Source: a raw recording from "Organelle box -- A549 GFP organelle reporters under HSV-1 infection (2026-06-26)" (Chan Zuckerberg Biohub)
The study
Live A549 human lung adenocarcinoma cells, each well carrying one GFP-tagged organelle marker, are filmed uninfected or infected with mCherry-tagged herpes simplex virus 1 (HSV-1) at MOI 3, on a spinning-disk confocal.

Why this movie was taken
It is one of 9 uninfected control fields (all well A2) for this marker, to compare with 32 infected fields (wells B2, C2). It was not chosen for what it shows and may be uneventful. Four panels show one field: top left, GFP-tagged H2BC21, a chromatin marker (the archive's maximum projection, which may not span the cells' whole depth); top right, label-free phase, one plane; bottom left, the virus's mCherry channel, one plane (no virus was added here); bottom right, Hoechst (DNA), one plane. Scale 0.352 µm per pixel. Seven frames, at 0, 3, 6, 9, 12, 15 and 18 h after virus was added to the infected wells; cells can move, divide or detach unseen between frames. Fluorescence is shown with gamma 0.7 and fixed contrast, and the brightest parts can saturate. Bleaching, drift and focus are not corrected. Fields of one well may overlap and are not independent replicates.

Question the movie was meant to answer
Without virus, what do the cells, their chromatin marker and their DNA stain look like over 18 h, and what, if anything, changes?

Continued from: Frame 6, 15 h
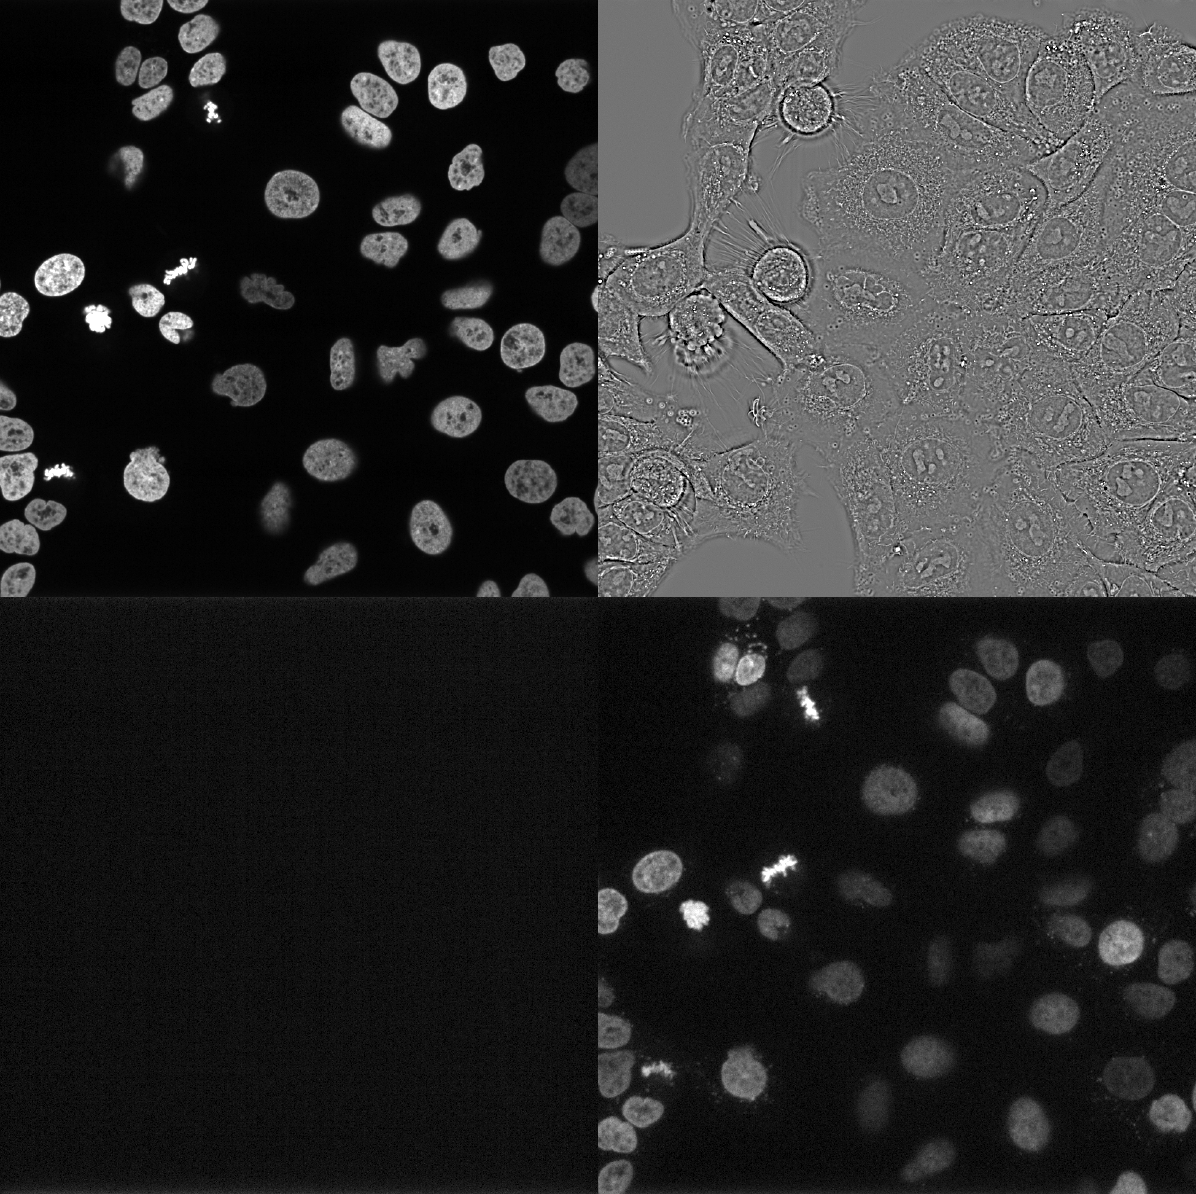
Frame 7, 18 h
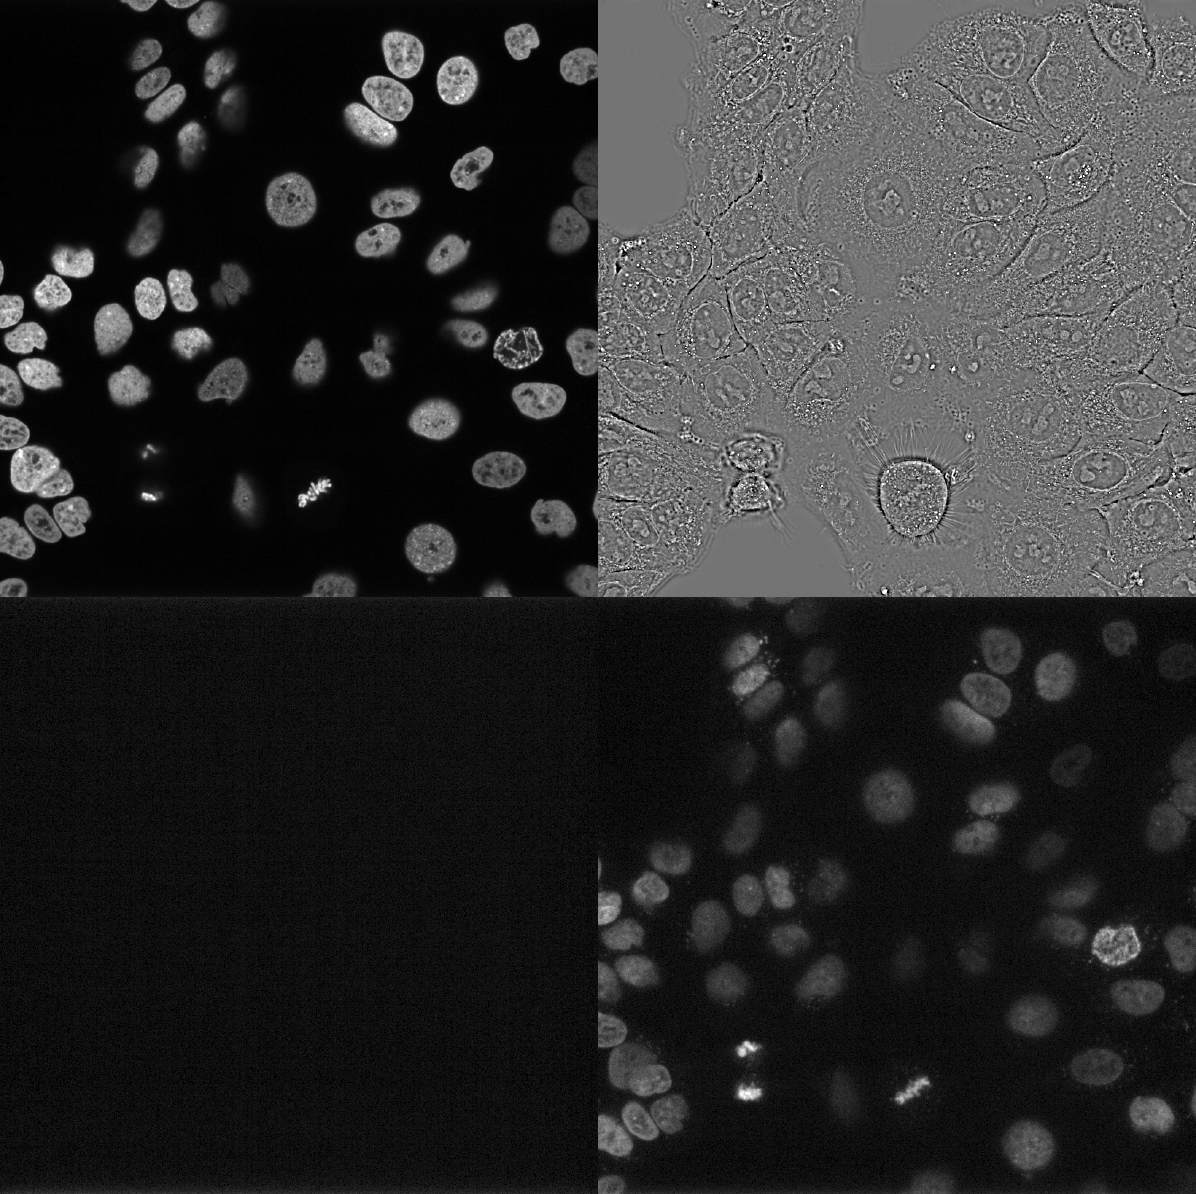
All four cells condensed at 15 h have left mitosis, and others have entered. The heavily lobed cell, single since 3 h, now probably divides: at its position two condensed chromatin masses, about 16 µm apart, lie in a pair of small, blebbing cells, fitting late anaphase or telophase. Its abnormal nucleus therefore did not block cycling. The masses differ about twofold in H2B and less in Hoechst, but the lower-centre pair at 12 h differed as much, so depth could explain it and unequal segregation cannot be inferred.

In the lower centre, a cell has rounded on retraction fibres around a metaphase plate. In the right sheet, a nucleus has condensed into threads and lost the nucleolus that phase showed at 15 h, while it stays bounded, slightly indented, in a still-spread cell, fitting prophase. Without virus, chromatin can thus gather at the nuclear rim, worth remembering when judging infected cells.

Left-island daughters have decondensed into crinkled nuclei and re-spread, closing the patches opened by rounding. Two crinkled nuclei lie where one large, bright interphase nucleus was at 15 h, so another cell there probably passed through all of mitosis unseen. The central lobed daughter is still lobed and looks more constricted, so its shape may persist. mCherry stays empty.

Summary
These A549 cells keep dividing and spreading without virus. Interphase nuclei hold H2B in a fine texture broken by nucleolar holes. To divide, a cell condenses this chromatin, rounds up on retraction fibres, separates its chromosomes, then decondenses and re-spreads. A cell with clumped chromatin at 0 h became a single, heavily lobed nucleus by 3 h, probably after failed segregation. One or two divisions had finished by 6 h and several more by 9 h, when a metaphase plate appears. Two cells were segregating chromosomes at 12 h, four were condensed at 15 h, and at 18 h the stages range from prophase to probable telophase. The 12 h lower-central pair was decondensed and spread by 15 h. The visible nuclei rose from about 50 to just over 60, although cells also crossed the field's edges. Bare substrate shrank from about 29% to 9% of the field as spreading cells closed most of the central gap, despite rounding cells briefly reopening patches at 15 h. One cell began with under a third of the typical H2B and reached its neighbours' level by 6 h, probably by adding tagged histone. No clear death was seen.

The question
The movie answers this partly. Most nuclei stay oval or mildly lobed, with H2B texture and nucleolar holes at all times; mCherry stays at background. What changes is cell-cycle stage: mitotic chromatin appears at 9, 12, 15 and 18 h, and probably at 0 h. The 15 h plates, 18 h prophase nucleus and lasting lobed nuclei show that compaction, rim-enriched chromatin, rounding and distortion need no virus. Sharper texture from 0 to 6 h is mostly focus. Typical interphase Hoechst falls steadily to less than half its 0 h level while H2B falls much less; bleaching, dye dilution and depth cannot be separated. Against this fading, the nucleus in prophase at 18 h had grown and gained Hoechst from 6 to 15 h, fitting DNA replication. One field with 3 h gaps cannot give division or death rates, or the difference from infected wells.

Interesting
1. The heavily lobed nucleus probably divided by 18 h, 15–18 h after a failed mitosis. Another control field of this well shows the same start, clumped chromatin in a spread cell at 0 h becoming one lobed nucleus by 3 h, but that nucleus stayed single to 18 h. So such cells may differ in whether they cycle again. Primary human fibroblasts can cycle after failed division if treatment does little damage (PMC554097). I am moderately confident, since the exit and re-entry were unseen. Imaging every 5 min with DNA-content measurement and p21 staining would test it.

2. Small Hoechst-positive specks lie outside nuclei at every time, most numerous at 6 and 9 h, without matching H2B and never over bare substrate. Another control field has them too. They tend to sit on high-contrast granules in phase, which favours dye in lysosomes or similar bodies, but mitochondrial DNA or mycoplasma remain possible. I am confident they exist, but not of their cause. LysoTracker, TFAM staining and mycoplasma PCR would separate these, and matter because cytoplasmic DNA could alter antiviral signalling.

3. Cells caught in mitosis went from none at 3 and 6 h to four at 15 h and three at 18 h. Three other control fields of this well together show only one or two at each time from 0 to 6 h and three or more from 9 h on, so a modest late rise may be real in this well. Partial synchrony after plating or handling, or simply more cells, could cause it. Confidence stays low: it is one well, and few cells. An EdU pulse or FUCCI reporter across wells would test it.

